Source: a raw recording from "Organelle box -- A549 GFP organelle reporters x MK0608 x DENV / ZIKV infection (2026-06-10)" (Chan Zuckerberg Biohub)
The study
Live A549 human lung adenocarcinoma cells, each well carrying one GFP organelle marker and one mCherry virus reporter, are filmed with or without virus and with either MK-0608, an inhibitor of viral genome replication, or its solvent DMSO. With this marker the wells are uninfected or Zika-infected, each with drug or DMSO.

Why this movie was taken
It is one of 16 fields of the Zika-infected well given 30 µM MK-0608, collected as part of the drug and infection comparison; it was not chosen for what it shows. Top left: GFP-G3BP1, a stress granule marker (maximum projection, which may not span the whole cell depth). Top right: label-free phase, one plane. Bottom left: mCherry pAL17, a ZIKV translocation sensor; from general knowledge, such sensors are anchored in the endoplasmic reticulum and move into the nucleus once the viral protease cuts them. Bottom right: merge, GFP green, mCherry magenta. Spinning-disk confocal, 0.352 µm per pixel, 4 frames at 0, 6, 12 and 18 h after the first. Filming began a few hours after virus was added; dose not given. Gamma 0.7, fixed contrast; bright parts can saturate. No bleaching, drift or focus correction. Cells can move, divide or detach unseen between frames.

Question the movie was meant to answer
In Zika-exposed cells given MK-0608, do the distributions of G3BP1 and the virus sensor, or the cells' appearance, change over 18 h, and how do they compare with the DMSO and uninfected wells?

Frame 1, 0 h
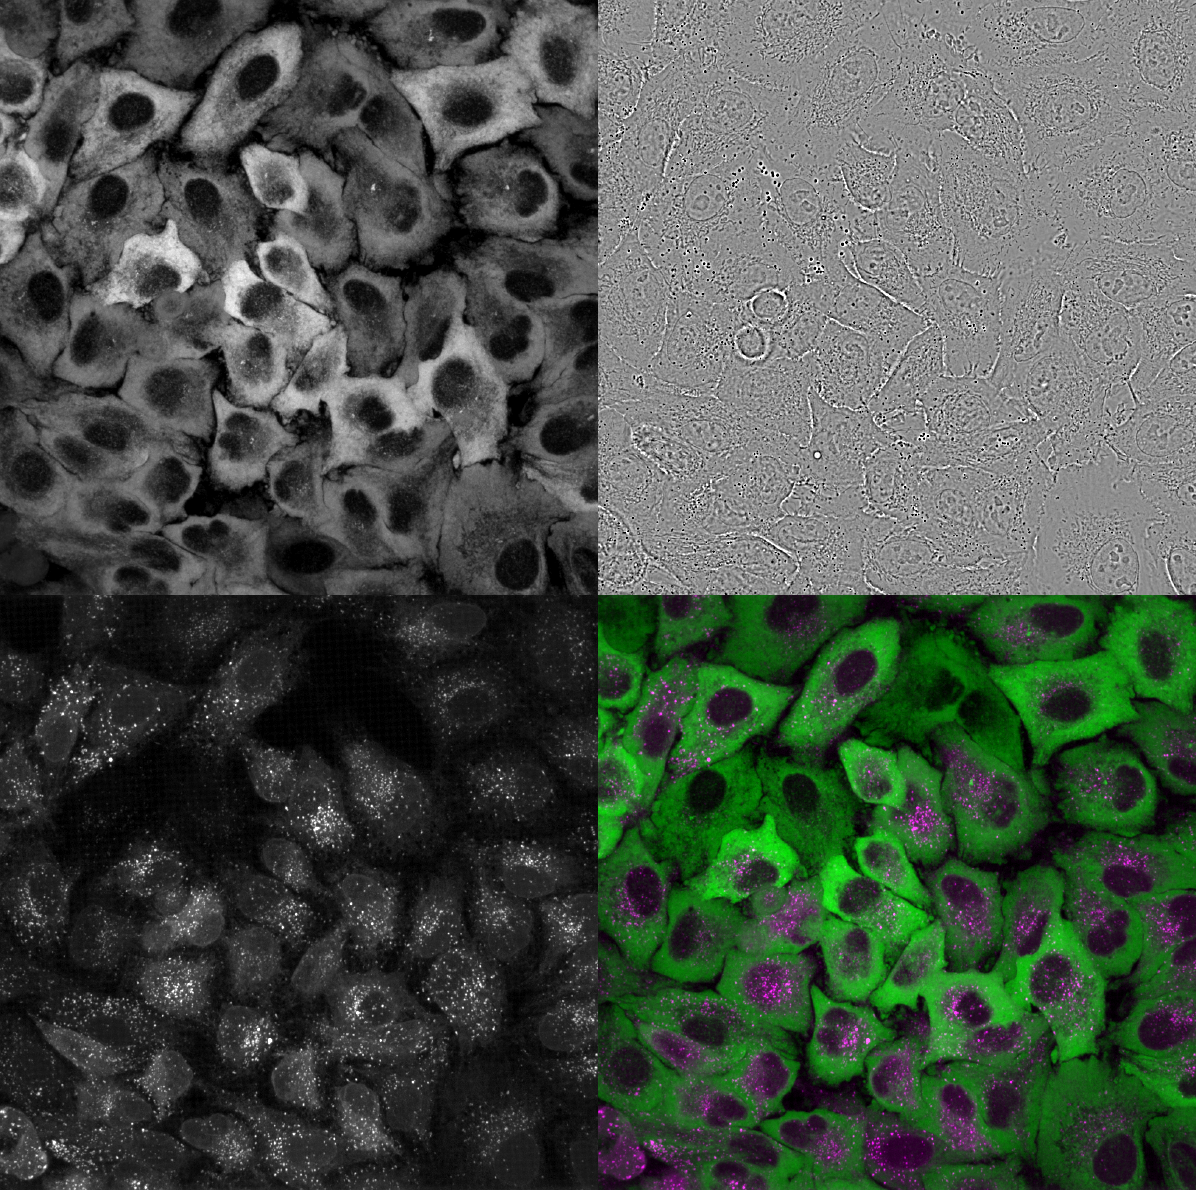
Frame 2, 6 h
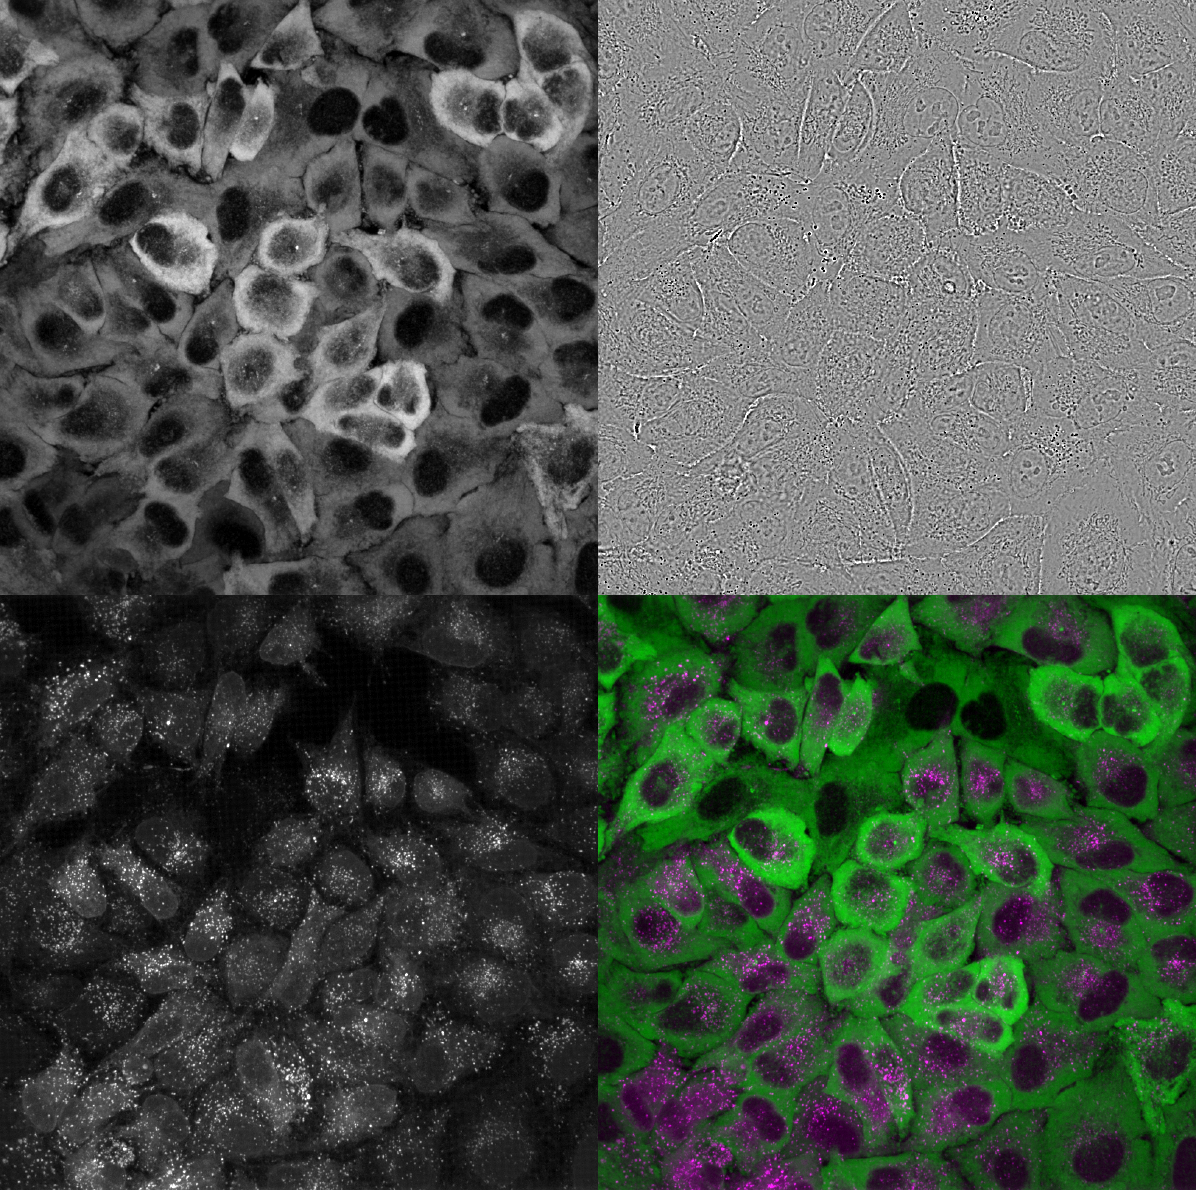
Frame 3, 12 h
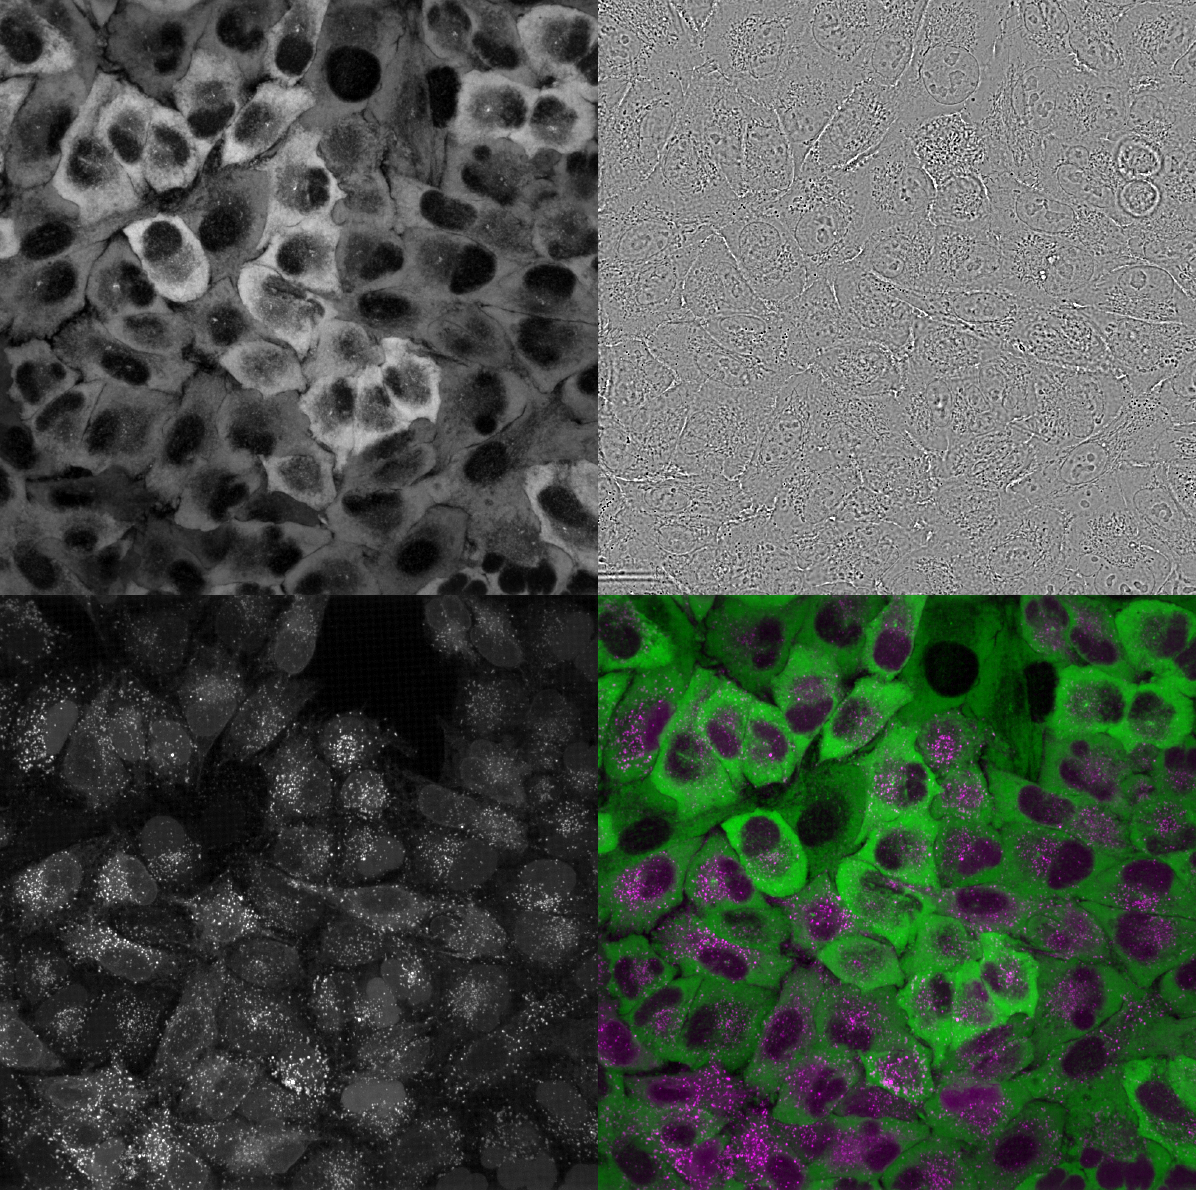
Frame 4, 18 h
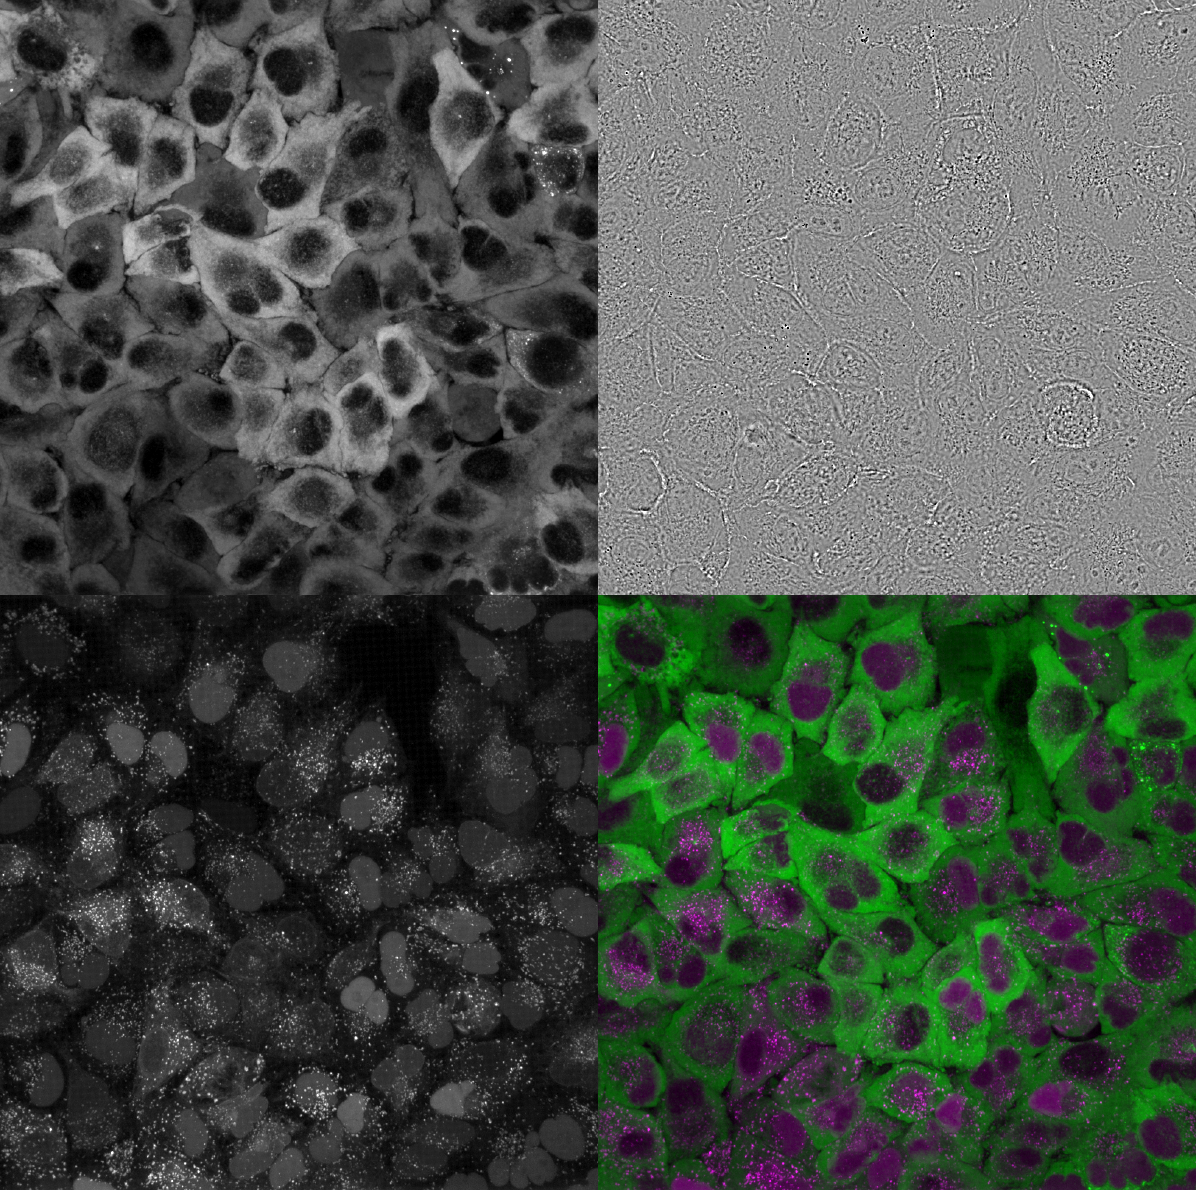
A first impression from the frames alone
Late, steep escape of the Zika sensor response under 30 µM MK-0608, uneven between fields. Frames: sensor-expressing nuclei above the uninfected range stay at about 9% at 0 and 6 h, then reach 19% at 12 h and 54% at 18 h. By 18 h smooth nuclear filling is obvious in many neighbouring cells. A second field of the same drug well reaches only about 11%, and uninfected wells show no rise. Established: MK-0608 targets genome copying, and translation of incoming genomes does not need copying. Inference: a long quiet period followed by a rise in many cells fits slowed replication crossing a protease threshold better than a few fully resistant viruses. The difference between fields could reflect local virus dose, cell density or uneven drug activation to the triphosphate. Steady translation from incoming genomes or second-round spread are alternatives.

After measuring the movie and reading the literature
Antiviral drug delays, not blocks, Zika sensor signal
In one well of Zika-exposed human lung cells given 30 µM of a drug that blocks viral genome copying, the sensor of viral enzyme activity still entered many nuclei in three of four fields by the last frame, about 3 to 9 hours later than in one undrugged field, while the fourth field showed little response.

What could not be tested comes first: viral RNA, protease amount, drug schedule and virus dose are all missing, there is one well per condition, and only one solvent field was opened. The delay is seen; its cause is inferred.

The sensor is thought to be held on the endoplasmic reticulum until the Zika protease frees it to enter the nucleus. In an uninfected field given MK-0608, few nuclei exceed the cut-off at any time (2/58 at 18 h). In the Zika field with solvent, counts are 3/39, 12/37, 22/29 and 21/29 at 0, 6, 12 and 18 h. In the main field, infected and given 30 µM drug, they are 1/33, 4/42, 10/45 and 27/50. Two other drug fields rise too (17/41 and 24/32 at 18 h) and one barely does (3/34). The order holds at three cut-offs and with stricter exclusion of gaps, and a detector using only the sensor channel agrees.

The drug fields reach 30% filled nuclei about 8.0, 8.4 and 3.0 h after the solvent field, with wide intervals, and the fourth never does. No drug field is steeper than solvent, so 'steep escape' is not supported; 'delayed and incomplete block' is.

The likeliest cause is ordinary leakage through a partial block. For this compound, half-effective doses are 1.3-20 µM and viral RNA fell only 1.7 log10 at 22 µM. Against that, 11 µM nearly abolished antigen there. Signs of productive infection are weak here: nuclear shape does not separate filled from unfilled nuclei, and G3BP1 spots rise clearly in only one drug field. Protease made from incoming genomes, second-round spread and late or lost drug all remain open.

The unevenness is real in these images but exaggerated. The segmentation drops lobed nuclei, several of which are moderately filled in the low field. By the detector that keeps them, that field is still weakest, with 15 objects against 33-52. Uneven infection would explain it without the drug, and solvent fields were not compared with each other.

The images could mislead in four ways. The record states a maximum projection for GFP only; if the sensor is projected too, perinuclear sensor above or below a nucleus could raise its ratio. Four frames 6 h apart make delays interpolated. Size reduction and gamma affect absolute values. All of this applies equally to the uninfected field, which stays flat, so it is unlikely to produce the rise.

The source has no paper. The drug's partial effect (PMC4862633) and such a reporter in Zika-infected A549 cells (PMC5850402) are published. What may be new is only their combination, field by field.

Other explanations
(1) Translation from incoming genomes without copying: could slowly cross a threshold. No measurement here excludes it; nuclear shape does not help, and granules favour productive infection only weakly, in one field. About 12%.
(2) Second-round spread from early escapees. For: late timing. Against: little neighbour clustering at 18 h in the drug fields (index D6_0 0.02, D6_7 -0.08, D6_12 -0.06; D6_6 0.16, p = 0.04). Weak test: spread through medium need not cluster, and DMSO at 12 h did cluster (0.35, p = 0.002). About 10%.
(3) Late drug addition or loss of drug: schedule not recorded. About 10%.
(4) Resistant variants: many dispersed cells within 18 h argue against; under 3%.
(5) Artefact of drug, focus, bleaching or display: the uninfected drug field does not rise; under 3%. 
For the unevenness: uneven virus adsorption, uneven drug, local cell state, position in the well (unknown), or exclusion of lobed nuclei, which exaggerates the D6_0 gap. In D6_0, 12 of 15 plateau objects lie on the left, suggesting a local gradient. D6_0 started with 10 scored nuclei at 0 h and looked sparse. Field-to-field variation under DMSO was not measured, so the unevenness cannot be assigned to the drug.

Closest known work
PMC4862633 (opened), nearest for the drug: 7DMA (MK-0608) on ZIKV in Vero cells. Same: dose-dependent, partial inhibition at tens of µM; delayed disease in mice. Differs: endpoint RNA, antigen and cell death; no A549, live sensor or within-well variation; 11 µM nearly abolished antigen.
PMC5850402 (opened), nearest for the readout: ER-anchored ZIKV protease reporter in A549, live, nuclear signal first seen by 10 h, fraction rising within 28 h then plateau. Passages read show no polymerase inhibitor.
PMC9640912 (opened): similar DENV reporter, nuclear signal from about 8 h; no polymerase inhibitor in passages read.
PMC12336820 (opened): protease specificity reporter; searched terms for polymerase or replication inhibitors gave no passage.
PMC12057363 (opened): 7-fluoro relative, mainly yellow fever virus; cites ZIKV EC50 3.7 µM.
PMC10627821 (abstract only): single-cell differences in EMCV replication; no drug.
Left as new: only the live, per-nucleus delay under this drug and its variation between fields.

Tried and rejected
Lobed nuclei as a sign of productive infection: visible by eye, but solidity does not separate filled from unfilled nuclei; dropped.
'Steep' rise: not steeper than DMSO; dropped.
A single delay of 6-9 h: D6_12 gives 3.0 h; widened to about 3-9 h.
Neighbour clustering: inconclusive; D6_6 p = 0.04 and DMSO 12 h p = 0.002, uncorrected.
Field overlap: edge strips correlate at most 0.57; a noisy self-match gives 0.98, so no matching edge at 0 h by this test.
Ratio against total sensor (rho 0.44-0.60 in three fields) is partly mechanical; ratio against G3BP1 not significant.
GFP-spot count is noisy: uninfected gives 45-119.
/data also held other7 and other9, which I had not opened; not used.

